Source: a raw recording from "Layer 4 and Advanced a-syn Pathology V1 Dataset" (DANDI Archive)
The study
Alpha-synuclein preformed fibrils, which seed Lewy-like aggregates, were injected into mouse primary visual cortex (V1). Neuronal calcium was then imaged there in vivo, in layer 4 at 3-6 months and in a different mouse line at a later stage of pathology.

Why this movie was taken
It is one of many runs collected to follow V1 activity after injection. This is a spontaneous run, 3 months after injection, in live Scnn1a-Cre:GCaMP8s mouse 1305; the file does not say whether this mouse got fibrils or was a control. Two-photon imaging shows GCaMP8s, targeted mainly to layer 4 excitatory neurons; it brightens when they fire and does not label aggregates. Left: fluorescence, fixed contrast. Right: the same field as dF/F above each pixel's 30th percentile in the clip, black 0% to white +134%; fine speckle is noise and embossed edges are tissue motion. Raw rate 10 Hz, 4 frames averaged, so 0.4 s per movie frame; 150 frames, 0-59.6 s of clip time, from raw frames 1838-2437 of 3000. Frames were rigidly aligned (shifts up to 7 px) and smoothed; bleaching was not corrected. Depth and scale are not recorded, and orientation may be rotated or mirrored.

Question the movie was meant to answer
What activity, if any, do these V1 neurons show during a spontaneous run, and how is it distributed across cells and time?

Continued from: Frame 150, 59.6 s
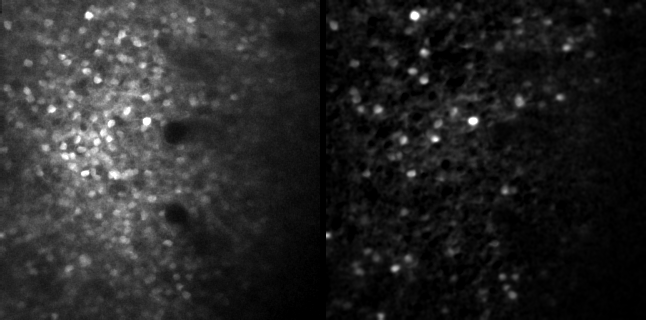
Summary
In V1, excitatory neurons, mainly in layer 4, combine thalamic and local recurrent input. Spikes admit calcium, which brightens GCaMP8s until it is cleared, so the movie follows recent firing rather than single spikes. Firing was already sparse at 0 s and kept changing hands. Nearby cells rose together around 5 s and then diverged, and both of the first leaders fired again by 6.8 s. A looser group switched on around 24.0 s, and two adjacent somata rose by 28.4 s; one was fading by 32.0 s while its partner stayed near its peak until about 35.6 s. From 46.0 to 47.6 s the whole field, vessel profiles included, dimmed by about 20%, mainly a shared loss of signal rather than silence; a few separated cells were firing strongly by 48.4-49.2 s. Several stayed bright for many seconds, probably through repeated spiking, and some were still active at 59.6 s amid a diffuse lift. Tissue movement complicated several moments, especially 8-16 s and 40-45 s, but compact somata often outlasted it. No population-wide burst of cell bodies appeared.

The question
The movie answers it partly. The neurons are spontaneously active: at any moment a scattered minority is well above baseline while most stay near rest, and the active set changes over seconds. The frames at 0.0, 26.4, 41.6 and 59.6 s show this distribution, and 28.4-35.6 s shows neighbours starting together but stopping separately. Frame 11.6 s shows why faint signals with embossed edges are insecure. Quiet tissue also looks slightly different after about 48 s than before 42 s, so part of the late turnover may be a changed focal plane. Spike counts, true silence and fast synchrony cannot be read at 0.4 s per frame, and the 30th-percentile baseline can hide steady firing. One minute, with no treatment or behaviour given, cannot show whether alpha-synuclein altered the activity.

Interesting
1. Some neurons seem to be reused. The 26.4 s leader and the cell that took over the row by 41.6 s occupy the same position, and a deep dense-zone soma bright at 0.0 s is bright again at 6.8 and 59.6 s. Certain cells may be more excitable or better connected. Moderately sure; track registered cells across the full run and compare with shuffled event times.

2. Neighbours sometimes fire together, as at 28.4 s. Shared thalamic input or local excitation could explain it, but chance is possible. Low confidence; measure correlation against distance after neuropil correction, then stimulate single cells optogenetically.

3. Diffuse lifts recur, as at 10.8 and 59.6 s, and the field dips at 46.0-47.6 s. Dendrites and axons could carry widespread calcium while cell bodies stay quiet, but vessel profiles, flank and quiet somata change along with the neuropil, so light or focus is at least as likely, above all for the dip. Low confidence; record a calcium-independent second label, several planes, and running and pupil size.

